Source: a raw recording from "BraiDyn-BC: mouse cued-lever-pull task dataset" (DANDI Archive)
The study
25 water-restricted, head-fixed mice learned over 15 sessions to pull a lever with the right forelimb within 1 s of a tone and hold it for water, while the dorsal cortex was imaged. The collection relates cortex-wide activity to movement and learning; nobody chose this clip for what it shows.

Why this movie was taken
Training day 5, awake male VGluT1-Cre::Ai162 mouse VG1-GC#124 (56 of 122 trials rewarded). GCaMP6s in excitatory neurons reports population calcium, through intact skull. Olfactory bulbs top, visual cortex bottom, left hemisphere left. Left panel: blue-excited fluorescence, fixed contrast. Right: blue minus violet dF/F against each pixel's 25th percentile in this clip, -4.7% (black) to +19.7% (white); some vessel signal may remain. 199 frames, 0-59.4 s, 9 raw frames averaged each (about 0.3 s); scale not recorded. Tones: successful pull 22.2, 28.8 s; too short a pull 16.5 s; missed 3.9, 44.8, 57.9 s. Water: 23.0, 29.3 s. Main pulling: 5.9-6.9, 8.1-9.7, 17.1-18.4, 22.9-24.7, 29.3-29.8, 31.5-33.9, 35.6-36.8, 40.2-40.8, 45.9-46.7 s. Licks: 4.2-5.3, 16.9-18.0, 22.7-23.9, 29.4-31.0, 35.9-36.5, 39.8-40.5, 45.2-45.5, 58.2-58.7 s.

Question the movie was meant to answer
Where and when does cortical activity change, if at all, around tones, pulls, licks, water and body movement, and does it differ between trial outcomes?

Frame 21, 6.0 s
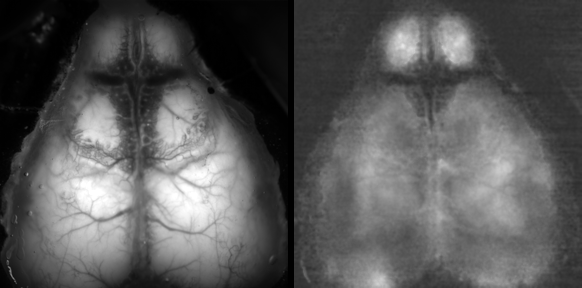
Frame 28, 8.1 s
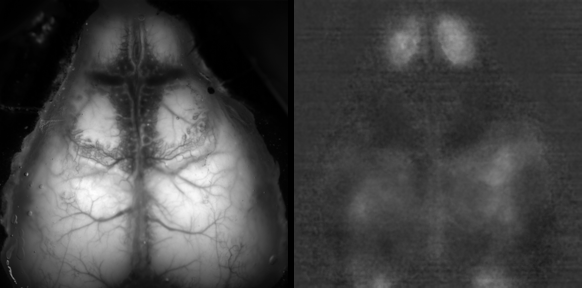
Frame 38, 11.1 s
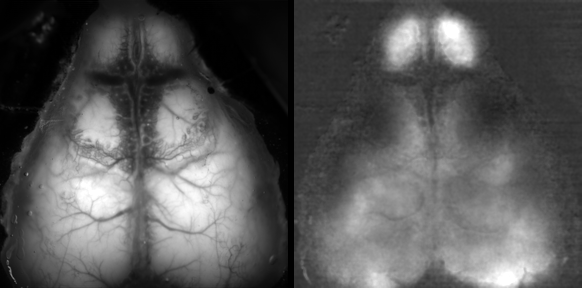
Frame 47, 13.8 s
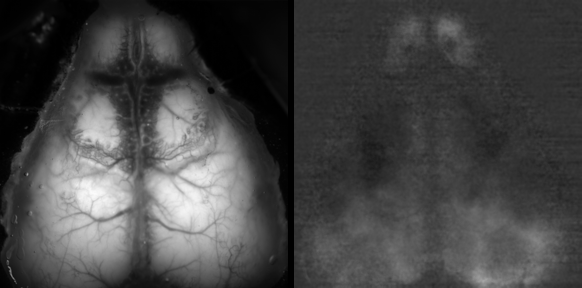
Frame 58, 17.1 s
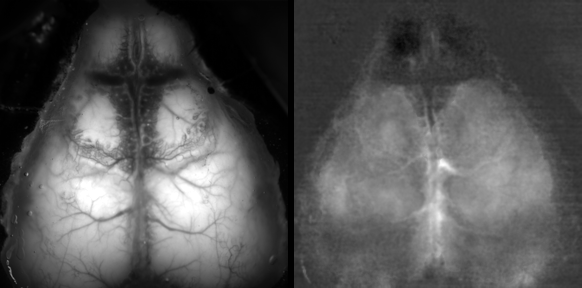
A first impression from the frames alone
Venous flare marks every lick onset but barely marks pulling. At all nine logged lick onsets the sinus and veins brighten, up to more than 30% (frames near 4.2-4.8, 16.8, 22.5, 29.4, 40.5, 45.6 and 58.5 s). Lick-free pulls give about a third of that or less, and the strong posterior activation at 11.7 and 54.0-54.3 s leaves the sinus dark. Cortical activation and lever movement are therefore not sufficient. Blood leaving draining veins is known at running onset in other mice. A mouth, neck or abdominal bracing action that changes venous pressure when licking starts is a guess. It matters because the same event inflates cortical dF/F exactly at trial onset, where a task signal would be sought.

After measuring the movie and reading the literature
Midline brain veins flash as mice lick and pull
In this one-minute clip the large veins along the brain's midline briefly brighten at all nine lick bouts, probably because blood leaves them, but across six clips from four mice the flash accompanied 46 of 59 lick bouts and mostly those combined with a lever pull, so it is not a marker of licking as such.

The wider test came out against the headline. Across six one-minute clips from four mice, 46 of 59 lick bouts carry a rapid brightening of the midline veins, and 6 of 56 flares have no logged lick. The tests that would settle the cause (axial brain position, pressure, EMG, video, full-rate violet traces) could not be run.

Within this clip the first reader was right. The sinus and its side veins, dark because blood absorbs light, brighten nine times, at all nine lick bouts and nowhere else; none of 3000 shifted lick schedules matches as well. Raw blue rises about 24-35%. Six lick-free pulls give no rapid flare, though two bumps of 3-5% occur, and strong posterior activity leaves the veins dark.

Three other mice repeat it (14/14, 4/4, 13/15), but they lick and pull together. The same mouse separates the actions: 2/8 licks at rest, 4/9 on day 10. There a missed tone at 9.7 s gives a 17% flare with neither action logged, and a long pull without licks holds the veins at about 9-13%. Counting all clips, lick plus pull flares in 43/45, lick alone in 3/14, pull alone in 4/36. Licking alone is not the trigger, nor is gross movement: vigorous pulling at rest does little. All pull-free licks come from one mouse, so even this split is provisional, and a full flare at 4.2 s preceded any pull.

What is seen is a change in light from veins. Reconstructed violet rises 10.7% in vein pixels that never clip, against 0.6% in equally bright lateral pixels and 0.6% in the same veins during other activity. That makes clipping, damping and calcium poor explanations. Averaging nine frames limits timing to 0.3 s but cannot place an event in veins only. In-plane shift is negligible. Loss of venous blood is the likeliest reading; bracing, pressure or constriction are untested. Axial brain motion stays open: licking and chewing are named as strong drivers of it (PMC12119086), and sharpness falls with the flare in this clip (rho -0.45), though not consistently elsewhere.

The practical concern is real at the midline and medial frontal cortex, where one-to-one subtraction leaves much of the signal. It was not shown for lateral or visual cortex, where reconstructed violet changes no more than on cement. The retrieved passages of the source paper, which uses regression, do not report it. PMC11931294 already reports early blood loss from the same draining veins at running onset; only the lick-and-pull setting is left as new.

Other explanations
(1) Axial brain or focus movement from jaw, neck or trunk action (about 20%; may coexist). For: PMC12119086 names chewing and licking with locomotion onset as strongest drivers of brain motion; sharpness correlates with the vein signal, rho -0.45 in the main clip (range -0.51 to +0.35, sign inconsistent); vein narrowing was not resolved. Against: no in-plane shift; vein-localised with no opposed bright/dark edges. Axial shift cannot be measured here. (2) A lick-specific mouth or jaw action (about 5%). For: 9/9 here, 8.8 s. Against: 3/14 pull-free licks. (3) Tone startle as sole cause (<5%). For: day-10 tone 9.7 s. Against: untoned flares at 8.8, 35.9, 39.8 s; tone 46.1 s on day 10 gave only about 2%. (4) Neural signal (<3%): reconstructed violet rises about 11% in vein. (5) Lamp, camera or display artefact (<2%).

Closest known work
Nearest: PMC11931294 (opened): running onset causes an early fall of total haemoglobin in large veins draining to the sagittal sinus and in meningeal veins. Same vessels and direction; differs in behaviour (running vs lick/pull), method and field. Left as new: only the behavioural setting, and the mismatch between single actions and flares. PMC12119086 (opened): GFP brightening at locomotion onset from hemodynamic occlusion; discusses the superior sagittal sinus; licking and chewing as drivers of brain motion. PMC4181491 (abstract only): most dural vessels constrict during locomotion. PMC4764666 (Gao and Drew, not openable): cited in PMC11931294 for dural constriction and pressure rise. Garborg et al. 2025: seen only as a reference, not found by search.

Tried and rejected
Tests that went against the finding: rest 2/8, day 10 4/9, 6 flares without licks. Tests that could not be run: full-rate violet traces, whole sessions, axial motion, jaw/trunk video, EMG, pressure, passive water. The variance-chosen mask in the rest movie picked other vessels with slow drift, so its result was replaced by the registered main mask, which revealed two small flares. My earlier draft said five day-10 lick bouts (39.4-47.7 s) lacked a rapid flare: their onsets do, but one rapid 6.5% rise occurs at 42.0 s inside a bout, after the missed tone at 41.7 s. Masks in the three other mice were selected by blue variance, so cortical signal may leak into small flares there. Processing: 9-frame averaging cannot create an event in veins only but limits timing to 0.3 s; the percentile baseline sets a fixed offset; clipping (up to 85% of mask pixels) and damping were tested and do not explain it; the 60-s excerpt does explain how 9/9 could look like a rule. Far-cortex inflation: reconstructed violet 0.3-1.5% in lateral/visual cortex, no different from cement (1.1%), so not shown.

